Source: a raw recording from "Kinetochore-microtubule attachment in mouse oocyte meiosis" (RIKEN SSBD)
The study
The authors ask how the stability of attachments between kinetochores and microtubules is regulated in time and space during meiosis I in mouse oocytes, looking at kinases and phosphatases, including PP2A.

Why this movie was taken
It is one of several recordings of oocytes expressing different PP2A regulatory subunits (B55, B56, PR72), each fused to three mEGFPs, apparently to compare where they localise. This oocyte expresses B55, according to the folder name; the isoform is not given. No drug treatment is mentioned. Left panel: confocal fluorescence, a maximum projection of 17 planes 1.5 µm apart, so depth is lost; green is the B55 fusion, magenta is H2B-mCherry (chromosomes). Right panel: transmitted light, middle plane only. There are 56 frames about 15 min apart, from 0 to 824.2 min; the stage at the first frame is not recorded. Each panel is 30 µm wide (0.068 µm per pixel). Ten frames are missing and black. Images are smoothed, with gamma 0.8 and one fixed contrast per channel, so a weak channel may show mostly background; bleaching is uncorrected. Jumps of the whole field are probably the microscope re-centring. It was not chosen for what it shows and may be uneventful.

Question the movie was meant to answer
Where is the B55 fusion in relation to the chromosomes, and does this change over the recording?

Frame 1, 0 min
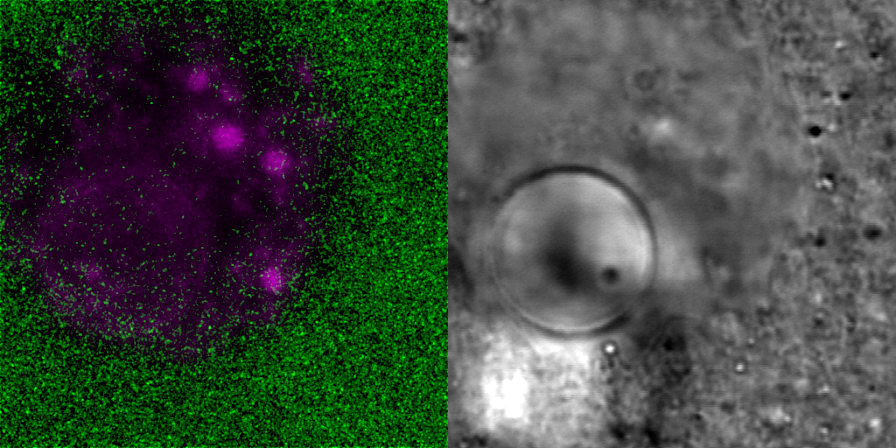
This mouse oocyte is still in prophase I arrest, with its germinal vesicle (the large nucleus) intact. In transmitted light, the smooth nucleoplasm holds one round nucleolus about 11 µm across, and granular cytoplasm surrounds the nucleus. H2B-mCherry marks a few compact foci, probably clustered pericentromeric heterochromatin, plus a weak nuclear haze; individual bivalents cannot be resolved.

When a mouse oocyte resumes meiosis, Cdk1 activation breaks down this nucleus, 20 bivalents condense, and microtubules gather them into a spindle that lacks centriolar centrosomes. Kinetochore-microtubule attachments start unstable and stabilise over hours, before homologues separate and a polar body is expelled. Phosphorylation by kinases such as Aurora B/C destabilises attachments, and phosphatases including PP2A oppose this. PP2A's regulatory subunits direct its catalytic core to particular substrates and places, so the comparison asks whether B55 goes to chromosomes, as B56 is known to do at kinetochores, or works elsewhere.

At this moment the B55 signal is cytoplasmic and largely absent from the germinal vesicle, with no enrichment on the chromatin foci. The nuclear envelope is therefore probably keeping the fusion away from the chromosomes. The signal is grainy, so detector noise and autofluorescence may contribute, and a small nuclear pool could go undetected.

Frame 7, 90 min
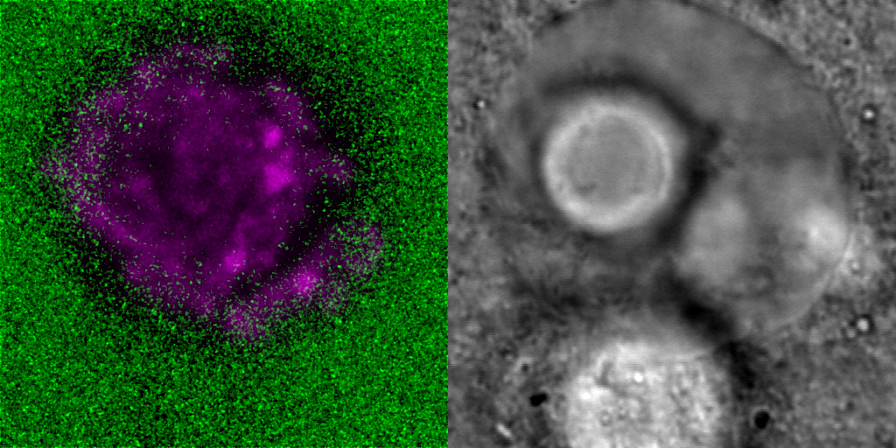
The oocyte still has its germinal vesicle at 90 min, but the nucleus is probably preparing to break down. Its envelope can still be traced as a smooth arc along one side, and the B55 fusion remains outside the nuclear region, so the compartment barrier is holding. The B55 specks over the nuclear rim could come from cytoplasm above or below it in the projection, so they are not evidence of entry.

Inside, the chromatin is reorganising. H2B-mCherry is brighter and more uneven, with strand-like texture around the nucleolus and several foci persisting. This fits early chromosome condensation, although continued synthesis and import of the H2B fusion could also raise the signal. The nucleolus keeps its size until 45 min, then appears about 9 µm across with a softer edge. Nucleoli are known to disassemble as Cdk1 activity rises before breakdown, but here a focus shift could explain much of the change.

B55 shows no enrichment on chromatin so far.

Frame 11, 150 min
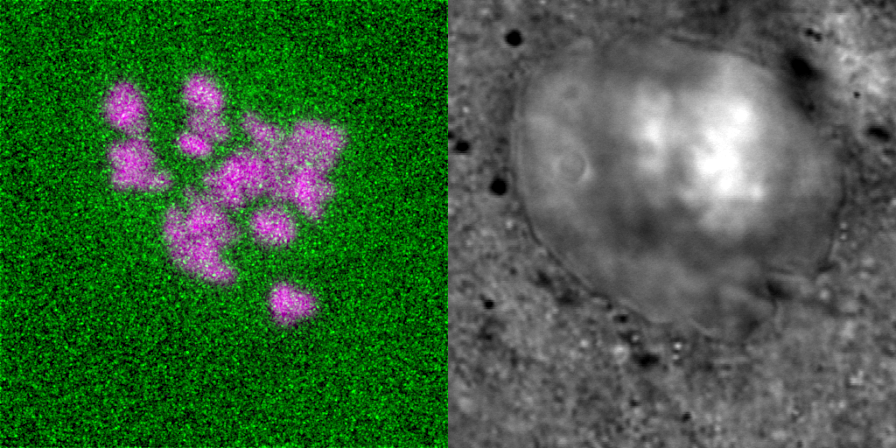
The oocyte has undergone germinal vesicle breakdown and entered prometaphase. At 105 min B55 was still excluded from the nucleus; by 150 min it fills the former nuclear space, so the envelope must have lost its barrier in between, probably through Cdk1-driven disassembly of pores and lamina. The unrecorded gap hides the order of events. Mixing is incomplete: a smooth, organelle-poor territory remains, with a wrinkled edge that may be envelope remnants. Soluble B55 has entered ahead of the larger organelles, and its signal there is even about 30% higher than in the surrounding cytoplasm, probably because a territory without organelles leaves more volume for a soluble protein.

The chromatin has condensed into bright, separate bodies, fewer than 20, so several bivalents probably overlap. The diffuse H2B haze is gone, consistent with unbound histone dispersing. The large nucleolus has also gone. It was still about 10 µm wide at 105 min, so the softening noted earlier was probably focus.

B55 now surrounds the chromosomes without enrichment on them: its signal over the chromatin is slightly lower than beside it. Access has changed, without clear evidence of recruitment.

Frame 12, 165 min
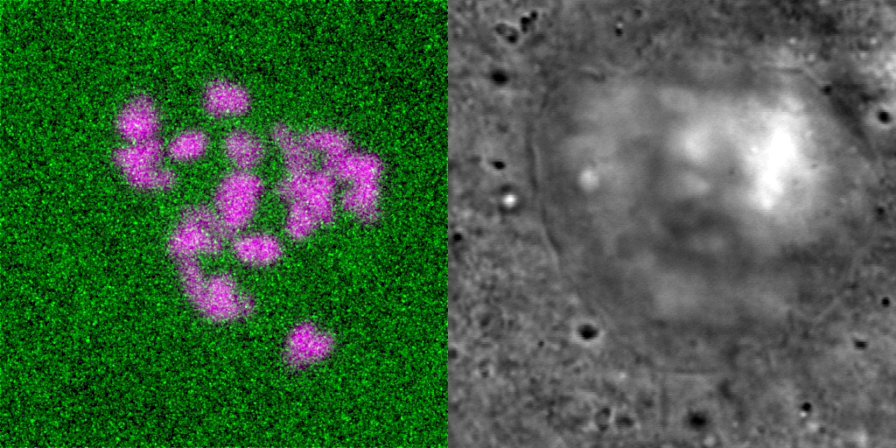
The oocyte is in early prometaphase, and its bivalents are becoming easier to tell apart but are not yet gathering. H2B-mCherry shows clumps that looked merged at 150 min now resolving into compact bodies roughly 3 µm across, though fewer than 20 can be counted. The group spans slightly more space, about 18 by 20 µm against 16 by 17 µm, beyond the drift it shares with the surrounding territory. Continued condensation and loss of chromosome-envelope tethers probably contribute, and early microtubules may push or pull individual bivalents. Microtubules are unlabelled, and rotation in the projection could also separate overlapping chromosomes.

The former nuclear territory stays about 22 µm wide, but its rim is fainter and the wrinkled fold is less evident. Envelope remnants are probably still dispersing, with cytoplasm mixing inward, although focus may soften the rim.

The extra B55 signal inside this territory shrinks from about 30% to 10-20% over the surrounding cytoplasm, as mixing would predict. B55 still does not accumulate on the chromosomes, so 15 more minutes of access have produced no visible recruitment.

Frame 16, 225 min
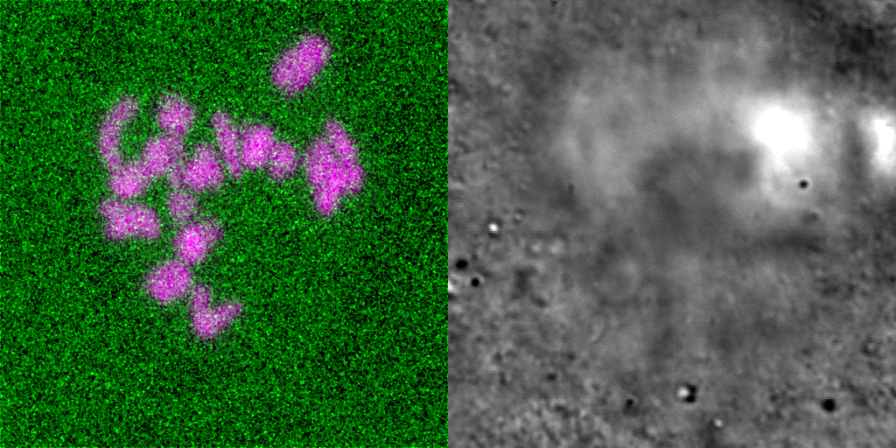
The oocyte stays in prometaphase, but its bivalents are rearranging, with no metaphase plate yet. Several that were clumped at 165 min have separated, some appearing as curved or V-shaped strands. The chromosome group lengthens from about 19 to 24 µm by 210 min, then measures about 20 µm at 225 min; outlying bivalents set much of this difference, so it does not establish lasting expansion or gathering.

By 225 min most bivalents form an open arc around a chromosome-poor space. In other mouse oocytes, microtubules first form an apolar ball, and bivalents move along its surface to form a belt at the future equator [PMC12457643]; this arc probably reflects that, although unlabelled microtubules and lost depth leave random spacing possible. Pulling could explain the elongated shapes, as could tilt.

The nuclear rim, still traceable at 165 min, is lost by 210 min, so its remnants have probably dispersed. The smooth central region could be residual nucleoplasm or space occupied by a forming spindle. B55 is not enriched on the chromosomes, but its signal stays almost a fifth higher in this smooth region than in the cytoplasm around it, as before.

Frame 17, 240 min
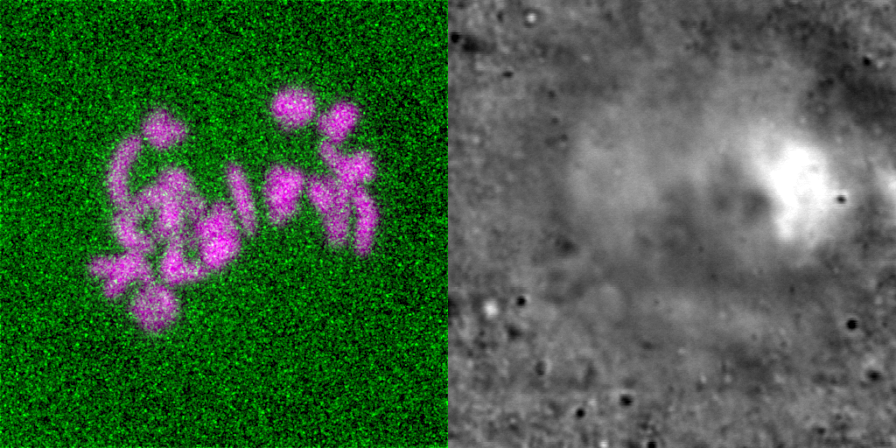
The oocyte remains in prometaphase, and its bivalents are being actively rearranged into a flatter, broader group. Their spread shortens from about 20 to 16.5 µm in one direction and widens from about 18 to 19.5 µm in the other. Outlying bivalents no longer stand so far from the rest, and most chromosomes now lie in two clusters with a few between them. Shared drift cannot change their relative spacing this way, but rotation of the group in the projection could.

Several bivalents appear as thin strands up to about 5 µm long, some roughly parallel and lying across the group's longer direction. Microtubules are probably pulling on them as a spindle axis emerges, although tilt could give the same shapes. The arc around a chromosome-poor space at 225 min has not persisted, which weakens the earlier microtubule-ball reading.

B55 shows no visible enrichment on the strands. Its shallow excess of about a fifth across the central region persists and does not follow individual bivalents, so this rearrangement brings no detectable recruitment.

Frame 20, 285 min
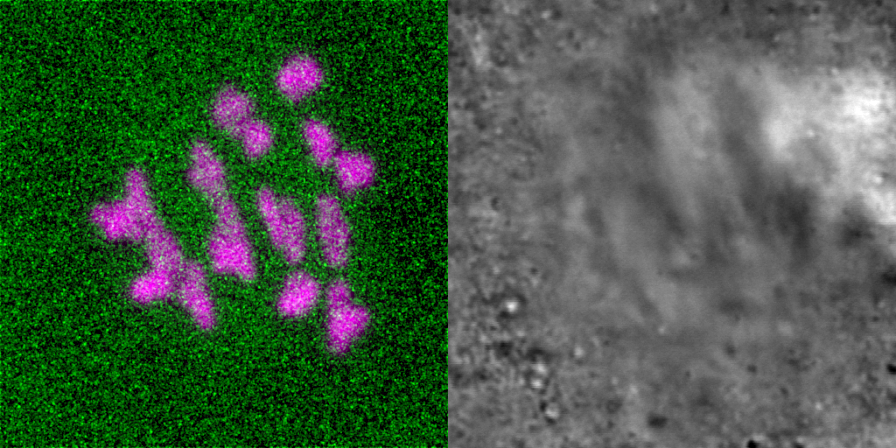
The oocyte is still in prometaphase, but its bivalents now share a direction, suggesting that a bipolar spindle is taking shape. At 255 min they were still crowded into two clusters and a few linking bodies. By 285 min these have opened into about a dozen spaced bodies, several about 5 µm long and nearly parallel. Transmitted light shows faint streaks running the same way and reaching beyond individual chromosomes, probably microtubule bundles or organelles aligned along them. This strengthens the emerging-axis reading at 240 min.

Microtubules are probably pulling some bivalents toward opposite poles, stretching them, although tilt and overlap still affect apparent shape. The group has lengthened along roughly this direction from about 16.5 to 20 µm while staying about 19 µm wide, so bivalents are spread along the axis rather than gathered into a plate. Spindle rotation could contribute.

B55 shows no convincing enrichment on stretched bivalents or their ends, though its signal is modestly higher across the streaked region than beside it. Overall it has dimmed by about a fifth since 240 min while H2B-mCherry has not, so a simple change of depth is unlikely; bleaching or loss of the fusion could explain it.

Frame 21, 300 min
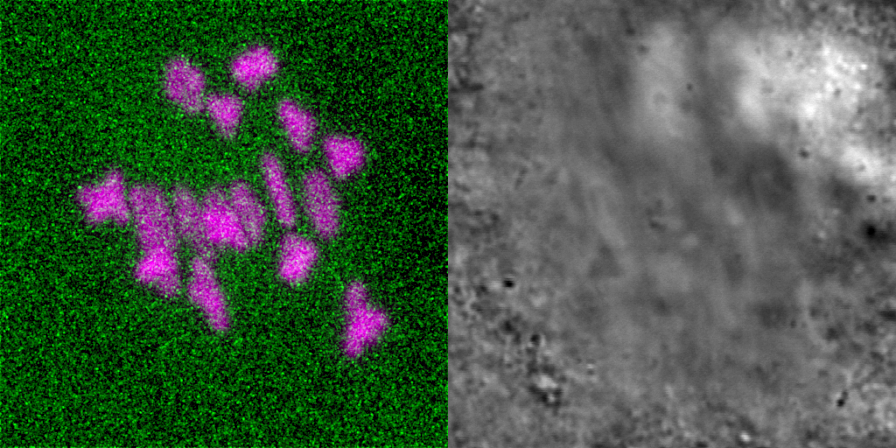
Bivalents in this prometaphase oocyte are beginning to congress, although the plate is incomplete. The chain-like clumps that ran along the shared axis at 285 min have given way to a row of side-by-side bodies about 17 µm across. Many are 4-5 µm long and still parallel to the streaks in transmitted light, as expected if microtubules pull each bivalent toward opposite poles while bringing it toward the spindle equator. Rotation or overlap in the projection could contribute, and individual identities are uncertain.

Progress is uneven. Five bodies form an arc to one side of the row, separated from much of it by a gap, and a V-shaped one lies on the other; its distance from its nearest neighbour grows from about 3.5 to 6 µm. These outliers keep the group about 21 µm long, and probably lack balanced attachments.

B55 remains diffuse and is not visibly enriched on aligned or outlying bivalents, so early alignment brings no detectable recruitment.

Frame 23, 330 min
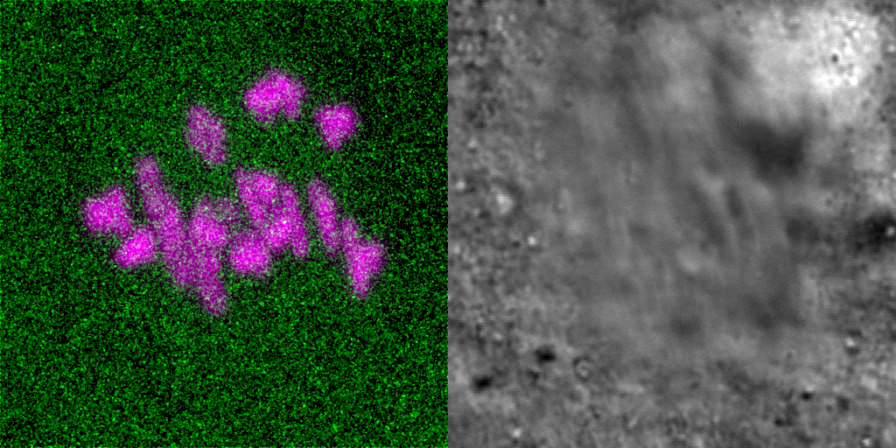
Congression continues in this prometaphase oocyte: the chromosome group shortens along the spindle axis from about 21 to 17 µm while staying about 20 µm wide. The V-shaped bivalent, which had been drifting away, reverses and now almost touches the end of the row, making most of that move after 315 min. It has probably gained microtubule contacts that pull it toward the equator, or been pushed there by motors on its arms. One body from the opposite arc had already reached the row by 315 min.

Alignment is still incomplete. Three bodies remain beyond a gap on that side; one is lobed and probably two overlapping bivalents. Within the row, an 11 µm chain probably contains several bivalents end to end, so the equator is not yet tight. Transmitted light shows clearer parallel streaks along the bivalents' direction, supporting the bipolar-spindle reading.

B55 shows no visible enrichment on either aligned or lagging bivalents. Its signal stays about 15-20% higher in the streaked territory than on the brighter flank, which could mean weak spindle association or simply fewer organelles there displacing a soluble protein.

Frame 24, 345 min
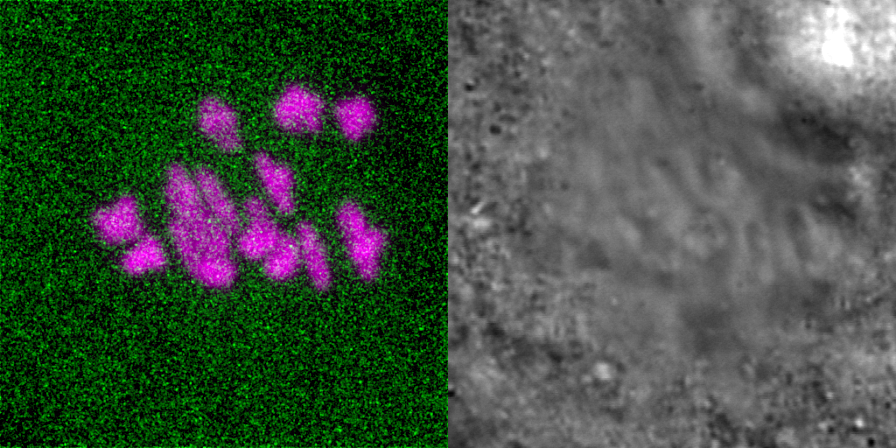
Congression in this prometaphase oocyte advances within the main row but stalls for the outlying bivalents. The group shortens along the spindle axis from about 16.5 to 14 µm while staying about 20 µm wide. Much of this comes from the long chain, which shrinks from about 12 to 9 µm as strands that lay end to end now overlap side by side. Microtubules are probably drawing their centres toward a common equator, although tilt in the projection could contribute.

The three outliers remain roughly 7-8 µm from the row, so they probably still lack balanced attachments. The lobed one is rounder and has not split, leaving its identity as two bivalents unproven. Another elongated bivalent now stands apart on the same side of the row, detached from the central cluster, which suggests that positions there are still adjustable.

Bivalents and transmitted-light streaks keep a shared direction, consistent with a persisting bipolar spindle. B55 stays diffuse, with no visible enrichment on aligned or outlying bivalents.

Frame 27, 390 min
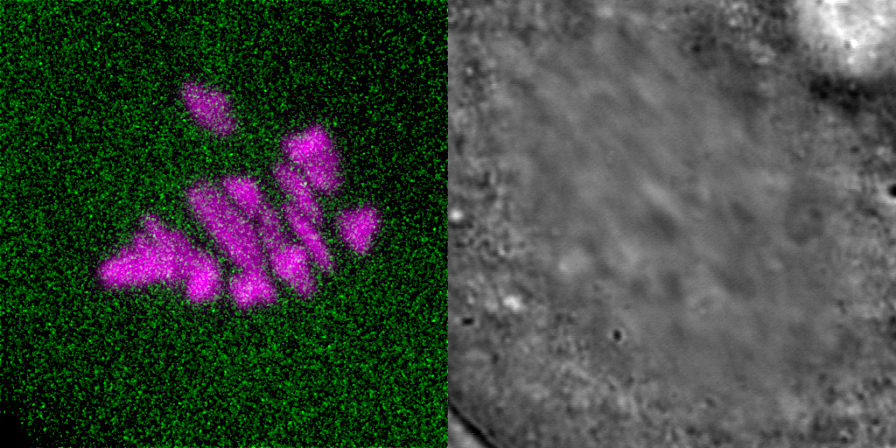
Two of the three outliers seen at 345 min are approaching the equator in this prometaphase oocyte, while the third is left behind. The lone compact body closes about 6 µm relative to the main row. The lobed one separates at 360 min into an elongated body and a rounder one, so it was probably two bivalents; both move closer and overlap by 390 min. They have probably gained contacts pulling them toward the equator. The remaining bivalent stays elongated along the spindle axis, but its gap to the row roughly doubles to 3 µm, suggesting unbalanced pulling.

Bivalents and transmitted-light streaks tilt together by about 10°, consistent with the spindle rotating as a unit. The row remains loose, so no tight plate exists yet.

B55 shows no enrichment on chromosomes. Its signal around them has fallen to less than half of its 240 min level, while total H2B-mCherry has lost only about a fifth. Bleaching or loss of the fusion could explain this, and depth may add to it. Signal drops sharply outside the newly visible cell edge, so much of the grain comes from the oocyte, as fusion or autofluorescence, rather than detector noise.

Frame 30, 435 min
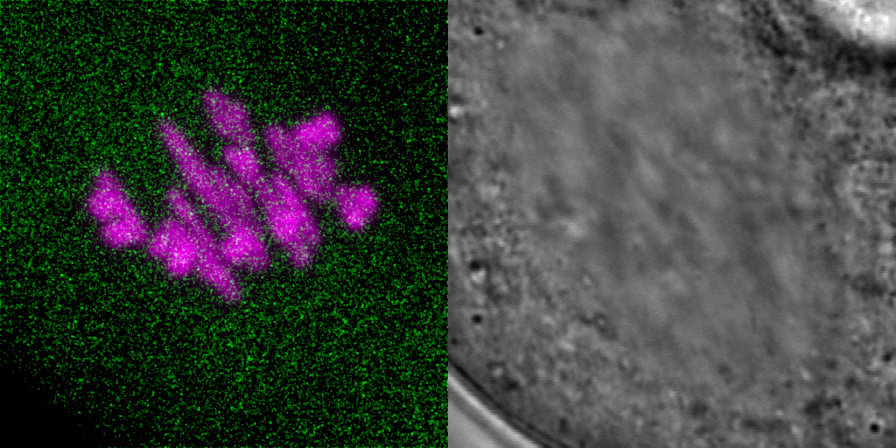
The last lagging bivalent is now being drawn back toward the equator, so this prometaphase oocyte keeps congressing. Its distance from the nearest compact body in the row falls from about 6 µm at 390 min to 4.7 at 420 and 3.2 at 435. That neighbour may also move outward, but the whole group still shortens along the spindle axis from about 16 to 13 µm, staying 17-18 µm wide. The bivalent has probably gained more balanced attachments.

Alignment is not settled. The merged mass at one end of the row opened into separate bodies by 420 min, two of which now lie almost touching. A central strand extends its tip about 3.5 µm poleward after 420 min, giving a chain near 10 µm long, probably overlapping bivalents still shifting position or stretched by microtubules.

The chromosomes also lie roughly 2 µm nearer the visible cortex. This shift is mostly across the spindle axis, so it is not clear evidence of spindle migration; oocyte rotation could explain it. B55 stays diffuse, without convincing enrichment on chromosomes.

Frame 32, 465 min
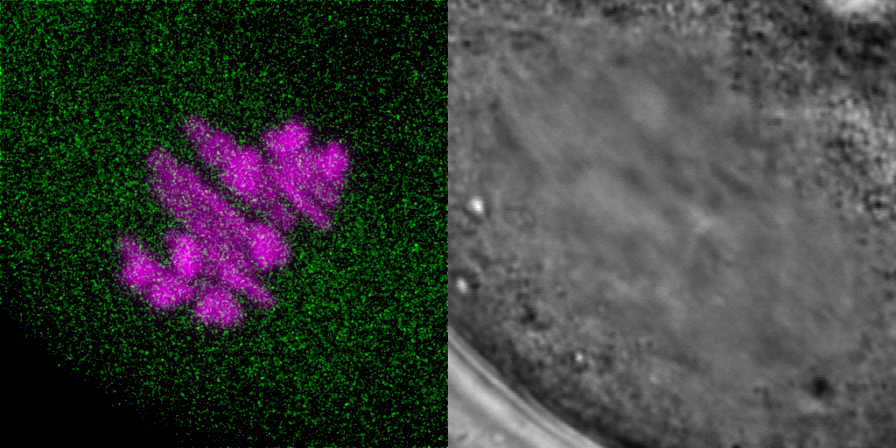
This oocyte remains in prometaphase, and its bivalents are closing into a more continuous row without forming a tight plate. Two separated bodies rejoin the others. The compact body at one end stays apart until 450 min, then merges with the end cluster. The last lagging bivalent barely changes its spacing from its compact neighbour until 450 min, then touches it by 465. Its tip still points poleward, so it has probably joined the row without centring.

The central chain noted at 435 min loses about 3 µm of poleward reach by 450 min, then a similar strand projects again by 465. Pulling on these bivalents is probably still fluctuating, although swapped overlaps in the projection could mimic this. The group therefore stays about 13 µm long along the axis.

Bivalents and transmitted-light streaks tilt together again, as if the spindle rotates as a unit. The chromosomes lie roughly 3 µm nearer the visible cortex, still mostly across the spindle axis, which again leaves oocyte rotation possible. B55 stays diffuse, with no convincing enrichment on chromosomes.

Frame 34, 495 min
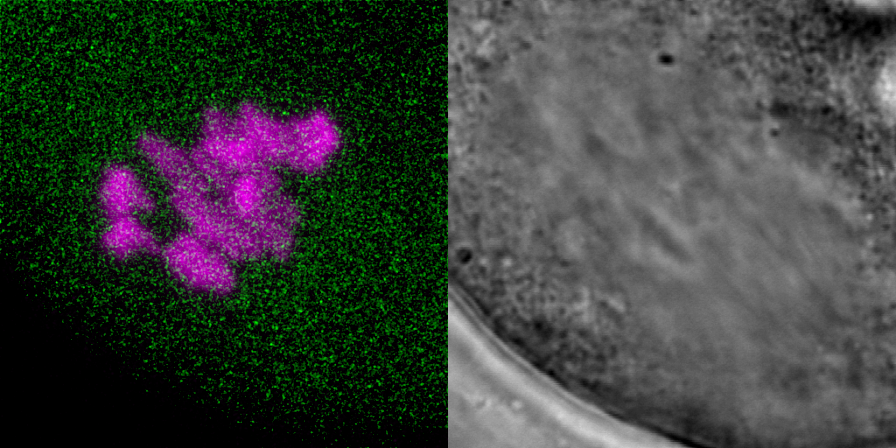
This oocyte remains in prometaphase, with some bivalents losing alignment as others gather, so the closing row seen at 465 min was not a settled plate. At the end of the row nearer the visible cortex, two bodies sit about 4 µm poleward of the central mass by 480 min, and by 495 they have opened into separate bodies about 3 µm apart. Microtubules are probably pulling them unevenly. In other mouse oocytes, bivalents often go through several rounds of attachment correction before stable biorientation, but rotation of the group in the projection could also displace them.

Beside them, two compact bodies spaced at 480 min form one elongated shape along the spindle axis by 495, either one bivalent or two overlapping. At the opposite end, the outer body merges with its cluster. These changes offset each other, leaving the group about 13 µm long and 17 µm wide. B55 stays diffuse, with no visible enrichment on the displaced bivalents, so renewed misalignment brings no detectable recruitment.

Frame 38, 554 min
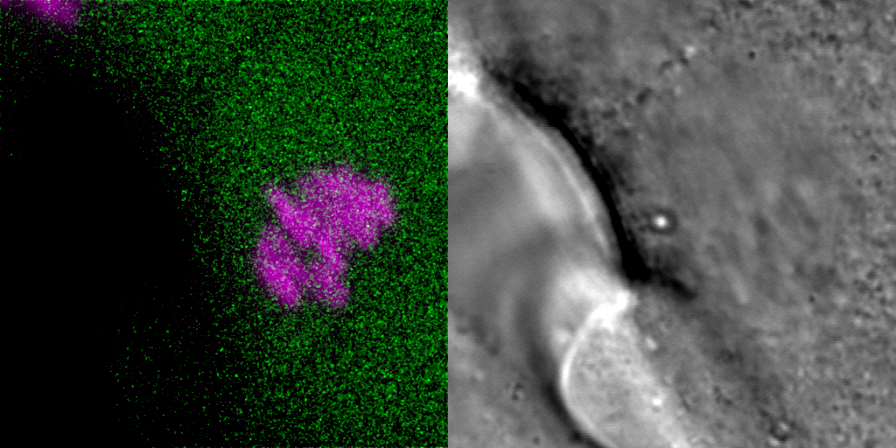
This oocyte has entered anaphase I, segregating its homologues between 539 and 554 min. Until 539 min the bivalents were still tightening: the displaced bodies at the cortical end rejoined the row by 510-524, and the group shortened along the spindle axis to about 11 µm, though never into a thin plate. By 554 a smaller chromosome set, about 8 by 11 µm, lies at least 23 µm from a second H2B mass cut off at the field edge. The smaller set carries a little over half of the H2B signal present at 539, close to what one set of homologues should keep, and the line joining the two masses follows the former spindle axis. In anaphase I separase cleaves arm cohesin, which lets homologues part. The cortex curves inward between the sets, probably as a cleavage furrow; no completed polar body is visible. The movement itself fell between two frames.

B55 is about 40% brighter in the cytoplasm, too abruptly to read as new protein without excluding changed position or depth. It remains unenriched on the chromosomes. In sea star oocytes, PP2A-B55 is reactivated between meiosis I and II and removes Cdk1 phosphorylation [PMC8370769], which need not require chromosome recruitment.

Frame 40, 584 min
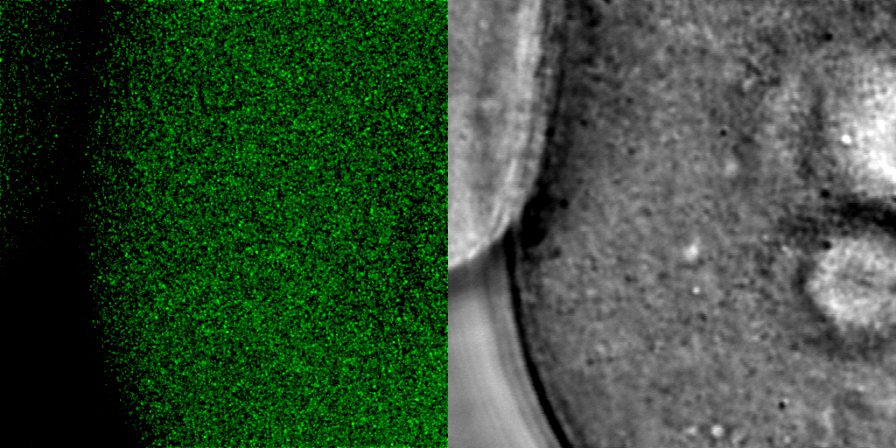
The oocyte has probably pinched off its first polar body, although its chromosomes cannot be followed because none are in view at 569 or 584 min. Both sets seen at 554 min have left the field, most likely because the oocyte rotated or the microscope re-centred on chromosome-free cytoplasm. Chromosomes would not vanish this completely within 15 minutes, so this says nothing about decondensation.

From 569 min a rounded body with weak B55 signal presses against the oocyte, and by 584 a narrow signal-free gap separates them. Its appearance straight after the inward curving of the cortex fits the first polar body, which inherits cytoplasm with B55. A sister oocyte expressing the same fusion has a chromatin-bearing polar body lying against its cortex in just this way. Here the body is cut off at the edge and shows no chromatin, so its identity and completed cytokinesis stay probable rather than proven.

B55 remains diffuse and bright across this chromosome-free cytoplasm, so its brightness does not depend on nearby chromosomes. The rise noted at 554 min may thus largely reflect sampling thicker or different cytoplasm. Smooth round structures, one about 6 µm across, are possibly vacuoles.

